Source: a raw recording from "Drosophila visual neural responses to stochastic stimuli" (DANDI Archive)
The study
The authors altered ion channel expression in single cell types of the fly's motion-detection circuit, to ask how the timing of excitatory and inhibitory inputs sets the speed tuning of motion detection. T4 cells (light edges) receive excitation from Mi1 and Tm3 and inhibition from Mi4 and CT1.

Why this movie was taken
It records Tm3 neurons in the optic lobe of a living female Drosophila carrying RNAi against the potassium channel slowpoke in Tm3; other files include controls and other manipulations. One two-photon panel (930 nm) shows GCaMP6f, brighter when calcium rises. The session used visual stimuli, but what was shown during this clip is not stored; horizontal stripes or uniform flicker are probably stray stimulus light. The clip lasts 59.69 s (195 frames, about 0.31 s apart, each averaging 4 raw frames), from late in the recording (raw frames 10137-10916 of 11577). Times assume 13 Hz; the series header says 3 Hz, taken to be an error. Frames appear already motion-corrected, which can leave black margins and jumps; bleaching is uncorrected. 1 px smoothing, fixed contrast, gamma 0.9, enlarged 2x; scale unknown; orientation may be rotated or mirrored.

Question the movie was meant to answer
Does the calcium signal of these Tm3 neurons change over the clip and, if so, when, where and how?

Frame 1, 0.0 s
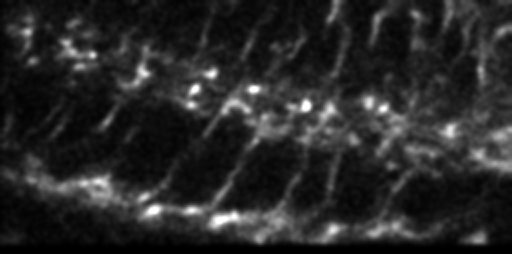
Tm3 neurons form an array across the fly's medulla, carrying light-increment (ON) signals inward. In other work, L1 dims its glutamate release when light rises, which helps relieve inhibition on Tm3, although GABA receptors also contribute to ON responses (PMC6845231). Tm3 then depolarizes, calcium enters, and its cholinergic terminals in the deepest medulla layers excite T4 dendrites. Slowpoke is a calcium-activated potassium channel that normally helps repolarize the membrane after calcium enters. Knocking it down in Tm3 could therefore change the size or duration of each response, and with it the timing of T4's fast excitation relative to inhibition from Mi4 and CT1.

Here the Tm3 array is cut lengthwise. Slender parallel neurites run between two layers of branched, swollen arbors, and further neurites extend beyond the central layer. Tm3 is known to receive input in layers M1 and M5 and to send output in M9/10 (PMC6845231), so the pair could be two input layers or one input and one output layer; the unknown orientation leaves this open. Tm3 arbors also spread over several columns and do not map one-to-one onto them (PMC5435463), so the shafts cannot be counted as columns.

GCaMP6f signal is strongest in compact varicosities within both layers and weaker along the connecting shafts, with clear differences between neighbours. Boutons hold more cytoplasm and probably more calcium channels than thin shafts, but reporter expression and focal depth also vary. One frame therefore gives a starting pattern and cannot show which cells are active.

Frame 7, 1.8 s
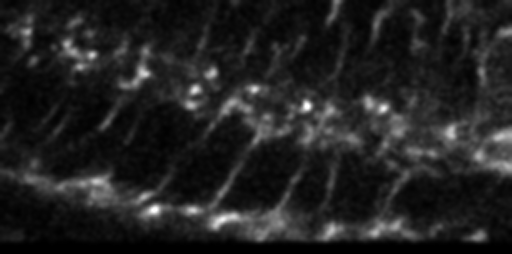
The Tm3 neurons hold a fairly high calcium signal over these 1.8 s, easing slightly with one recovery at 1.2 s and no discrete response in either arbor layer. The same varicosities stay brightest, and neither the bouton-rich layers nor the shafts joining them show a rise that builds and decays. Some boutons end dimmer, but individual varicosities vary by 10-20% between neighbouring frames, so this is not a convincing fall in calcium.

Short stretches of the thin shafts fade and reappear without a matching change in their arbors. Slight movement of the brain through the focal plane probably explains this, since calcium entering a neurite would be unlikely to shift its outline.

A steady signal does not mean silent cells. Tm3 may be resting, or may be held depolarized by an input that began before the clip; only a later rise or fall can tell these apart. This stretch cannot show whether losing Slowpoke changes repolarization.

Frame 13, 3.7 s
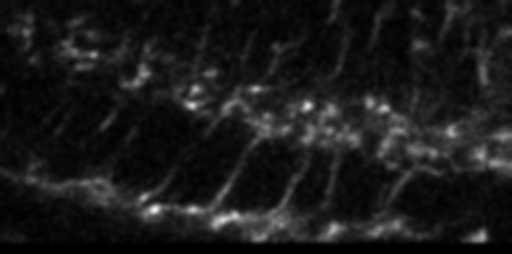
The Tm3 neurons lose calcium together between about 2.5 and 3.7 s, probably because a shared visual drive has ended. The array's signal falls by almost 30%, in both arbor layers, in the neurites beyond the central layer and along the shafts, while a bright body outside the Tm3 array keeps its level. The pattern of varicosities barely changes, so the cells dim in place and no single cell or layer switches off alone.

Withdrawing ON drive from many Tm3 cells would repolarize them, close calcium channels in their boutons and let pumps clear the calcium. The central boutons and neurites drop within about a second, while shafts and the diffuse arbors facing them decline more gently. A small change in focus may add to the fading of a few fine branches, but it would not dim the whole array so evenly.

The opening level was therefore probably an active state rather than rest. How the fall compares with normal repolarization cannot be judged from this one decline.

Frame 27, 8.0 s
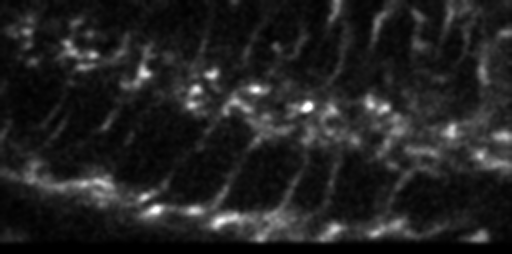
The Tm3 neurons stay low until about 7.1 s, then brighten across the array between 7.4 and 8.0 s, most probably because a shared input depolarizes them and calcium enters. The signal climbs by about 45% in little more than half a second. Central boutons, second-layer arbors and neurites beyond the central layer rise together, and the most prominent shaft also gains signal.

The brightening happens in place: the same varicosities and outlines are present before and after. Compact boutons and outer neurites roughly double in some places, while the diffuse arbors facing the shafts rise by about a fifth and more slowly. Boutons may admit calcium faster than these thicker or more mixed arbors, or may lie in sharper focus.

The tissue does slip sideways by less than a shaft's width in the second half of the low period and returns by 7.4 s, so movement may sharpen part of the onset. It cannot easily lift both layers and the shafts together while the bright body outside the array stays constant.

The low lasted nearly five seconds, so the earlier fall was a sustained change and not fluctuation.

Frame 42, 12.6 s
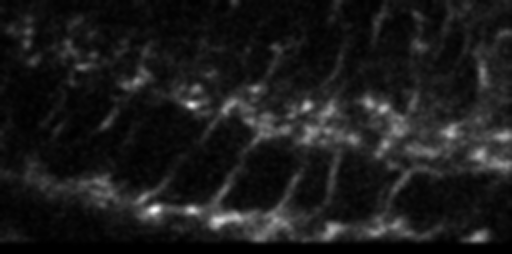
The Tm3 neurons keep their raised calcium from 8.3 to about 12 s, then lose it within roughly half a second around 12.5 s, as expected if the input that excited them ends. The plateau lasts nearly five seconds with only small swings. By 12.9 s the array has dropped by about a third, in both arbor layers and in the neurites beyond the central layer, while the bright body outside the array is unchanged.

The parts of the cells do not empty at one speed. Central boutons and outer neurites are almost down by 12.6 s, whereas the shafts and the diffuse arbors facing them still hold most of their signal. That lag makes a shaft traceable from layer to layer as the boutons around it dim. Calcium probably leaves small boutons faster than the shafts, although slight refocusing could also help a shaft stand out.

In other work Tm3 responds only transiently to a steady light step (PMC6845231), so a plateau this long suggests ongoing, changing stimulation. The fall shows no obvious sluggishness, but by itself it cannot show what Slowpoke loss does.

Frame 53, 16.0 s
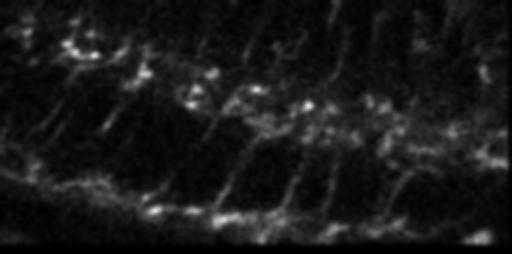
The Tm3 arbors at the end of the array that dimmed by 12.6 s regain their signal in two steps, but the tissue is probably moving through focus more than the cells are depolarizing. They are faintest at 13.2 s, a crescent of boutons stands out by 13.8 s, weakens at 14.8 s, then returns brighter at 15.4 and 16.0 s.

As the crescent appears, a bar-shaped varicosity beside it fades. At 14.8 s that varicosity partly returns, and a neighbouring shaft again becomes traceable almost end to end, before breaking up by 16.0 s. One set of neurites replacing another, and then swapping back, fits a shifting plane better than calcium entry and clearance.

Several shaft-facing boutons in the middle of the central layer dim meanwhile, and the brightest second-layer boutons barely change. Local ON drive could add to the rise within the crescent, but this is not a clear Tm3 response and does not test Slowpoke's role.

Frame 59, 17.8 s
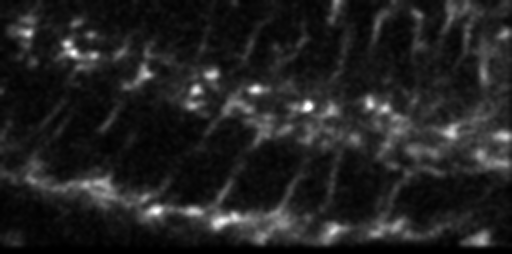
The Tm3 neurons sink to a low at 16.9-17.2 s, then brighten abruptly in both arbor layers by 17.5 s and keep climbing to 17.8 s, most probably as a renewed shared input depolarizes them. The signal rises by almost 60% in about 0.6 s, starting in the same varicosities as the rise near 7.6 s, ten seconds earlier. Central boutons nearly double, neurites beyond the central layer double, and second-layer arbors gain about 40%.

Shared ON drive can do this, because many cells depolarize at once and open calcium channels in their boutons. The shafts and the shaft-facing arbors also gain, by a quarter to a third, but lag behind the boutons, as they did on the previous rise. The bright body outside the array does not follow the cycle.

The crescent at the end of the array behaves differently. It had already been bright at 16.0 s, faded with the tissue's small sideways slip and now returns with the rest, so focal shift probably adds to its signal. With no decay seen yet in this cycle, recovery cannot be judged.

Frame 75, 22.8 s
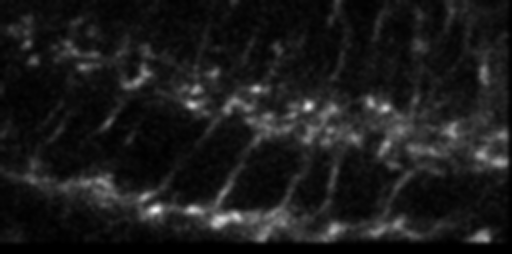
The Tm3 neurons hold their raised calcium for about four and a half seconds, then lose it between 22.2 and 22.8 s, ten seconds after the previous loss. A shared drive that ends on a schedule is the simplest cause, since the whole array dims by about a quarter while the bright body outside it does not.

Crescent boutons, the neurites beyond the central layer and the left part of the second layer fall most, and the brightest second-layer boutons also drop by nearly a fifth. The connecting shafts barely change at first. Their slower loss leaves a shaft traceable from one layer to the other as the arbors around it dim, which repeats the sequence at 12.6 s and fits calcium lingering in the shafts.

The empty margin that appears at the edge shows slow sideways drift of the brain, but this drift does not follow the rise and fall. The crescent is the part most likely to be affected by tilt.

A plateau with this length and repeat suggests a block of stimulation, so the four-second hold does not measure slowed repolarization after Slowpoke knockdown.

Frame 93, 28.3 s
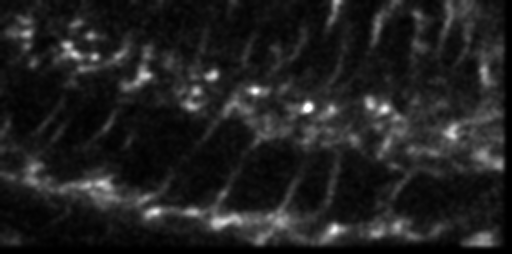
The Tm3 neurons stay at a low signal until about 27.4 s, then climb from 27.7 to 28.3 s as shared drive probably returns. Both arbor layers and the neurites beyond the central layer gain together, with a brief setback at 28.0 s, and boutons rise ahead of the shaft-facing arbors.

The timing now carries the argument: broad rises near 7.6, 17.6 and 28 s alternate with losses near 2.8, 12.5 and 22.6 s, about five seconds up and five down. An unmanipulated Tm3 fly and one overexpressing Slowpoke, imaged in the same study, show the same ten-second cycle with far larger steps. A period shared between brains must come from the visual stimulus, and makes stimulus-driven calcium entry much likelier than a rhythm of the brain's own movement.

The crescent brightens earlier, from about 26.5 s, while the rest of the array is still low and the tissue has slipped slightly sideways. That early gain is probably tilt, and does not show those cells receiving the stimulus first.

Tm3 responses to a light step are transient in other work (PMC6845231), so each plateau probably reflects changing contrast over several seconds, not one step held on.

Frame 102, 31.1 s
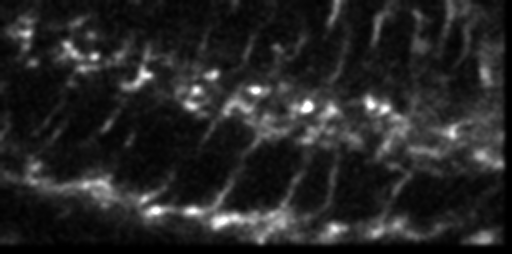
The Tm3 neurons keep and slightly build the raised calcium reached by 28.3 s, probably because the visual drive is still on. Two brief dips interrupt the plateau, at 29.2 and 30.8 s, and are followed by recovery within about 0.3 s. By 31.1 s central boutons, shaft-facing arbors and both parts of the second layer are all brighter than at 28.3 s.

The dips are strongest in small boutons and the crescent, whereas shafts and shaft-facing arbors change by only a few percent. Single boutons flicker at least as much during the low periods, when drive is probably absent, so slight focal jitter is a better explanation for much of this flicker than changing calcium. It matters most for objects as small as a bouton. A changing stimulus could add real modulation that this sampling cannot separate.

The shafts continue to gain signal slowly through the plateau, as expected if calcium builds more gradually there.

The slow plateau is the neural response and the flicker rides on it. Neither measures repolarization without Slowpoke.

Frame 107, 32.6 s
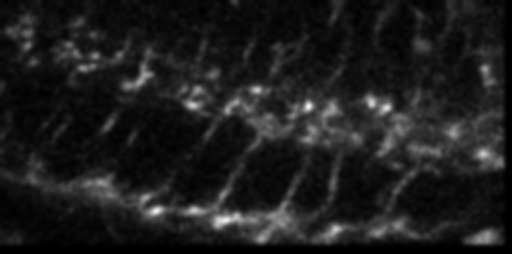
The Tm3 neurons hold their raised signal until 32.3 s, then lose about a quarter of it within one frame and a third within two, about 10 s after the loss near 22.6 s. This fourth scheduled fall fits the end of a stimulus block: shared ON drive is withdrawn, many cells repolarize together, and calcium entry falls.

The crescent of boutons, the left part of the second layer and neurites beyond the central layer fade most, by about 40%. The brightest second-layer boutons drop too, by about a quarter, so the second layer is not spared. Connecting shafts lose little more than a tenth over the same frame and remain traceable, again lagging behind the boutons.

A first step this fast approaches the limit set by GCaMP6f and by the frame interval, so slight movement may sharpen it. The bright body outside the array does not dim, which excludes a change in illumination.

The prompt fall gives no sign of slowed recovery. A control fly's boutons take about a second to fall in the same phase, so this Slowpoke-knockdown array is, if anything, no slower, although single flies cannot settle it.

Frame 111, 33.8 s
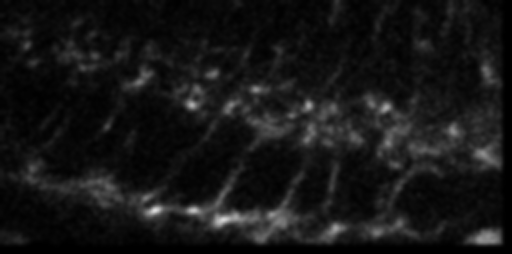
The Tm3 neurons keep losing signal after the drop at 32.6 s, now mainly in the structures that lagged, as calcium continues to be cleared once drive has stopped. Shaft-facing arbors, which held 60 units of every 69 through the first step, lose another quarter by 33.8 s. The connecting shafts lose about a fifth, the second layer about a fifth, and central boutons continue down with one brief recovery at 33.2 s.

The order is the same as after the earlier losses: compact boutons and outer neurites empty first, shafts and shaft-facing arbors follow over one to two seconds. Thicker neurites have less membrane per volume across which to pump calcium out, and may also receive calcium diffusing from elsewhere, so a lag would be expected. Different background light above and below the focal plane could exaggerate it.

The crescent stays faint, and a shaft loses its curved lower end, so small shifts of the plane still shape individual outlines. The broad decline does not need them.

The prompt step at 32.6 s was therefore the first part of a longer clearance. Its tail cannot be credited to Slowpoke loss without many more flies.

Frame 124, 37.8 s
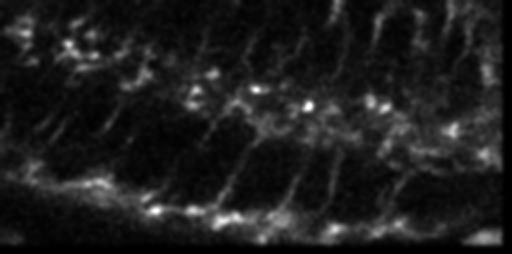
The Tm3 neurons leave the low state together between 37.2 and 37.8 s, about ten seconds after the rise at 28 s, most probably as the stimulus returns and calcium enters many cells. The array's signal gains about 40% in two frames. Central boutons rise by half or more, neurites beyond the central layer nearly double, and the left part of the second layer gains two thirds. Shafts and shaft-facing arbors rise by only about a sixth so far.

The crescent again takes its own course. It brightens faintly at 35.1 s and clearly by 35.7 s while everything else is still low, dips at 37.2 s, then returns with the rest. The tissue sits displaced sideways by less than a shaft's width through much of this low period and is returning as the rise begins, so the crescent's early gain is probably tilt. The same sequence occurred in earlier low periods.

A few outlines change near the arch, where a varicosity gives way to an arched neurite, which also fits slight refocusing. The broad rise, however, happens in place in both layers. It repeats a schedule that other Tm3 flies share, so neural drive is its likeliest cause. Slowpoke's role remains untested.

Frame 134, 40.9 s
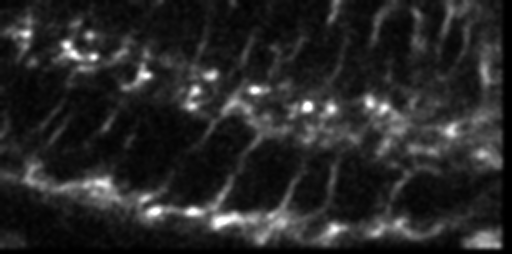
The Tm3 neurons go on filling with calcium after 37.8 s, reach a plateau by about 38.5 s and then peak near 40.9 s, as expected while the visual drive remains on. Both arbor layers take part: the brightest second-layer boutons gain more than a quarter over these three seconds, central boutons gain a similar amount, and shafts rise by about half, continuing the slow climb that lags behind the boutons.

A shallow sag between about 39.4 and 40.3 s dims parts of the array by a few percent, with one frame near 39.7 s lower still. The crescent softens and sharpens again across it. During the sag a shaft can be followed almost to the second layer and another gains a curved upper end, so slight movement in depth probably contributes to these details.

One mid-layer bouton becomes compact and bright beside a neighbour that was already bright, which calcium entry or sharper focus could equally produce.

The plateau resembles those after 8, 17.5 and 28 s in length and level, so the cells show no obvious fatigue. The hold reflects the stimulus block and says nothing about slowed repolarization without Slowpoke.

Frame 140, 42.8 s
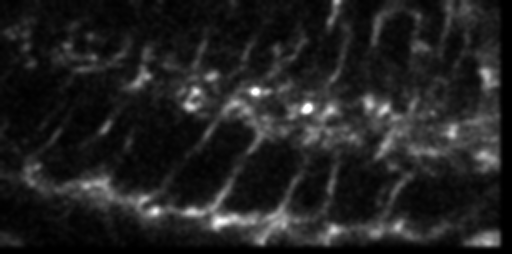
The Tm3 neurons begin to leave the raised state at 42.8 s, about 10 s after the last loss. Withdrawal of shared ON drive on a stimulus schedule, closing calcium channels in many cells, is the likeliest cause. The array is only a tenth below its plateau at 42.8 s, so most of the loss is still to come.

The crescent leads, softening by 41.5 s, recovering by 42.2 s, then losing over half its signal by 42.8 s. It is the region most sensitive to the tissue's small tilts, so its early drop is probably partly focal. The left part of the second layer follows, down by about a quarter, and the brightest second-layer boutons dip by a tenth or more. Two compact mid-layer varicosities stay bright, and the shafts hold their level.

Shafts that keep their calcium as the arbors near them begin to dim become easier to trace, and a looped neurite beyond the central layer joins up. This repeats the order seen at the earlier losses and does not by itself require a focal shift.

The start of the fall shows no slowed recovery, but cannot test Slowpoke's role.

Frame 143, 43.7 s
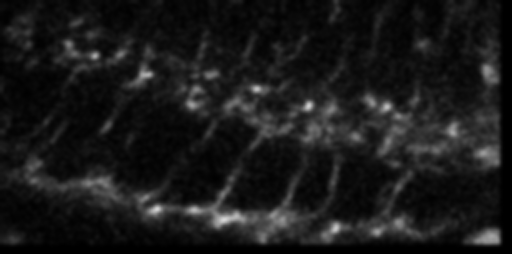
The Tm3 neurons complete their fall at 43.1 s, losing almost a quarter of their signal in one frame across both arbor layers, as calcium is cleared after shared drive ends. The two compact mid-layer varicosities that had stayed bright at 42.8 s drop by about 40%, so their sparing was a delay of one frame. A partial rebound at 43.4 s is followed by a further decline.

Shafts and shaft-facing arbors again lag: they keep most of their signal at 43.1 s and slip by about a tenth to a fifth by 43.7 s. Their slower clearance is a repeated feature of these cells in this fly.

The crescent goes the other way, reappearing at 43.4 s with new bright points and keeping part of that gain at 43.7 s. Thin shafts below it also become traceable, while the looped neurite beyond the central layer loses its arch. Local input could load those boutons, but this exchange of outlines fits a small tilt better, and the same return followed the loss at 12.6 s.

The main fall therefore reads as calcium, with movement confined mostly to the crescent's end of the array. One fly cannot show whether Slowpoke loss alters its speed.

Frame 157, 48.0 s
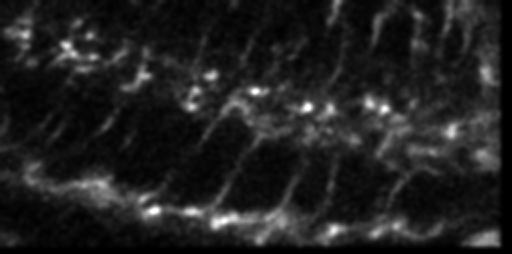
The Tm3 neurons sink to a shared low near 45.8 s, then climb in steps to a raised signal by 48.0 s, most probably through calcium entry as the stimulus returns. This is about 10 s after the rise at 37.8 s, making it the fifth in a regular series. The steepest part comes between 46.8 and 48.0 s, when the array gains about 45%.

Compact boutons in both layers brighten in place, including the brightest second-layer ones, and neurites beyond the central layer more than double from the low. Shaft-facing arbors gain about a fifth and the shafts a quarter, on their usual slower course. Repeated ON drive would produce this pattern of fast boutons and slow shafts.

The crescent stays visible through the low, when the tissue is again displaced slightly sideways, and an arched neurite sharpens at 48.0 s. These details suggest a small tilt late in each low period. The tilt may itself be a movement of the fly linked to the stimulus, but it is too small to account for the rise in both layers.

A calcium response to a scheduled stimulus is now well supported. Slowpoke's effect on it remains untested.

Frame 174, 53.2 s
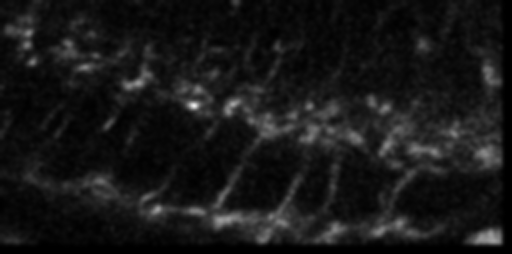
The Tm3 neurons hold their raised calcium from 48.0 to 52.6 s, then lose it by 53.2 s, again about 10 s after the last loss. The plateau is about a tenth lower than earlier ones and interrupted by small dips. At 52.3 s central boutons, the crescent and the brightest second-layer boutons all dim, but they rebound one frame later, at 52.6 s, to the highest level of this plateau. The dip is therefore a flicker and not the start of the fall.

The fall at 52.9-53.2 s begins on schedule, as withdrawal of shared drive would predict. It goes further than any before it, however. By 53.2 s the second layer is already below the floor of the earlier low periods, most neurites beyond the central layer have almost vanished, and one bright central bouton is half its usual low, while shaft-facing arbors remain near their normal level. The bright body outside the array is unchanged.

Calcium clearance alone should stop near the usual resting signal. The excess loss in some structures but not others suggests the tissue has begun to leave the focal plane on top of the stimulus-driven fall. Slowpoke's role remains untested.

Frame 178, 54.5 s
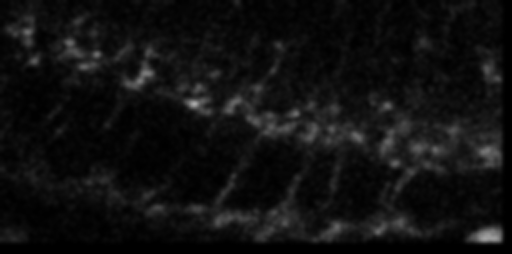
The Tm3 neurons keep losing signal well past their usual low, most probably because the tissue is leaving the focal plane after the stimulus-driven fall. By 54.5 s the brightest second-layer boutons hold little more than a third of their normal low-period signal and the left part of that layer about a third. The shafts have thinned to about two thirds. Shaft-facing arbors are down by only about a quarter, and the bright body outside the array has not dimmed, so neither illumination nor bleaching explains the loss.

Reduced ON drive lowers Tm3 calcium to a floor that was similar in all five earlier low periods. Calcium could in principle sink below that floor, but it should then do so with the same pattern of brightness across the array. Instead the pattern changes more than in any earlier phase, and the tissue jumps sideways at about 54.2 s.

The central layer follows late: the crescent's boutons sharpen by 54.2 s before softening, and a neurite beyond the layer becomes traceable down to it. A tilt that takes the second layer out first would do this. The decline is thus a poor measure of calcium clearance and says nothing about repolarization after Slowpoke knockdown.

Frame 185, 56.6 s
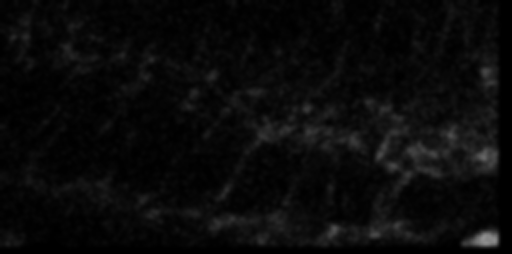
The Tm3 neurons lose most of their remaining signal in the left half of the central layer, probably because that tissue tilts out of focus while calcium also stays low. The steepest fall comes between 54.5 and 55.1 s, when the crescent's boutons and the bright mid-layer varicosities fade together. The right end of the layer dims less and keeps its arbor outlines.

Different neurites then take the place of the lost boutons. A thin process crosses the gap left by an arched arbor by 55.4 s, and a compact varicosity just beyond it brightens until 56.0 s, then fades by 56.6 s. Falling ON drive would dim boutons in place, not swap them for other structures.

Shafts and second-layer boutons go on fading as well, to about a quarter to a half of their usual low-period signal, while the bright body outside the array keeps its level. The loss is thus specific to the Tm3 array, and its unevenness along the array points to a changed plane more than to calcium. The fall cannot measure repolarization after Slowpoke loss.

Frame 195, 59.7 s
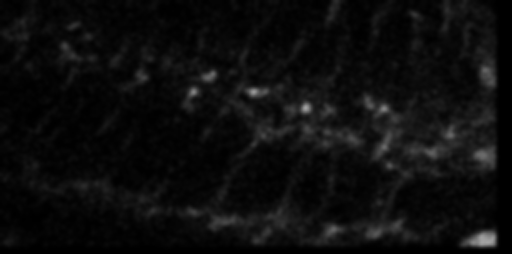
The Tm3 neurons brighten briefly and patchily near 57 s, with swings too fast and too selective to be calcium alone. At 57.2 s a row of compact varicosities along the outer edge of the central layer brightens sharply, together with neurites beyond it; the brightest bouton climbs more than sixfold in about 0.6 s, where earlier rises lifted it by half to twofold. They stay bright at 57.5 s, fade strongly by 58.2 s and are faint at 58.8 s.

Shaft-facing arbors gain only about a fifth and the second layer stays far below its normal level. The brightest bouton rebounds at 59.1 s with the outer neurites, then dims by 59.7 s as boutons farther left, including the crescent, brighten slightly. Such trading fits a plane tilting across the array.

The timing also argues against a simple response. The jump comes nearly a second before the next rise was due, at about 57.9 s, and the signal is already falling when a plateau should begin. Some ON-driven calcium may be hidden in the small gains of the shaft-facing arbors and second layer, but with the cells mostly out of focus it cannot be measured, and Slowpoke's role is untested.

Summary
Tm3 neurons carry light-increment signals inward through the medulla. In other work, ON input depolarizes them, calcium enters their boutons, and acetylcholine release excites T4. Slowpoke normally helps end such depolarizations. Here, two bouton-rich arbor layers are joined by thin shafts, with GCaMP6f signal strongest in the varicosities.

The clip opens in a raised state. Tm3 signal then fell near 2.8, 12.5, 22.6, 32.6, 43 and 53 s and rose near 7.6, 17.6, 28, 37.8 and 47.8 s, a cycle of 10.05 s with about five seconds up and five down. Raised levels were about 1.3-1.8 times the low ones in boutons, shafts and outer neurites of both layers. The cells brightened in place, while a bright body outside the array stayed constant. Boutons changed within about half a second; shafts and shaft-facing arbors lagged by one to two seconds.

Movement was a smaller effect through the first five cycles: the tissue slipped sideways by less than a shaft's width late in the low periods, when the crescent at one end brightened. After 53 s the array sank far below its usual floor, unevenly, probably because it left the focal plane. A jump near 57 s was brief and patchy.

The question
Yes. The calcium signal of these Tm3 neurons probably rises and falls with a stimulus block every 10 s, in both arbor layers, the shafts and the outer neurites. The same period appears in an unmanipulated Tm3 fly (10.0 s), a fly overexpressing Slowpoke (10.05 s) and another knockdown fly (9.95 s), so it comes from the stimulus and not from this brain's own movement. The stimulus itself is not recorded. Because Tm3 responds transiently to a steady light step (PMC6845231), plateaus of five seconds suggest changing contrast.

From 53 s on, calcium cannot be read, because focus changed too. The knockdown's effect is also not measurable: the fall here was no slower than in the one control fly examined, but flies differ in imaging plane and response size.

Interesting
First, shafts and shaft-facing arbors cleared more slowly than boutons, taking up to two seconds against half a second or less. Calcium may leave small boutons faster, or the sharpest boutons may be exaggerated by slight refocusing. I have moderate confidence in the lag but low confidence in its cause, because shafts in the control fly fell together with the broad arbor layer. Imaging single Tm3 cells with a calcium-insensitive red marker would test it.

Second, the crescent brightened in the low periods, near 16, 27, 36 and 45 s, before the rest of the array rose. Those cells might receive a different stimulus, but the gain went with a small sideways slip, so I favour tilt, with moderate confidence. The slip recurs each cycle, so the fly may move when the stimulus changes. Tracking the fly during fast volumetric imaging would show this.

Third, responses here were modest, about 1.5-fold in the brightest arbors against 1.9-fold in the control, 2.3-fold with overexpression and 3.6-fold in another knockdown. Two knockdown flies at opposite extremes suggest that fly and plane matter more than genotype. Many flies, with the stimulus recorded, would be needed to find Slowpoke's effect.

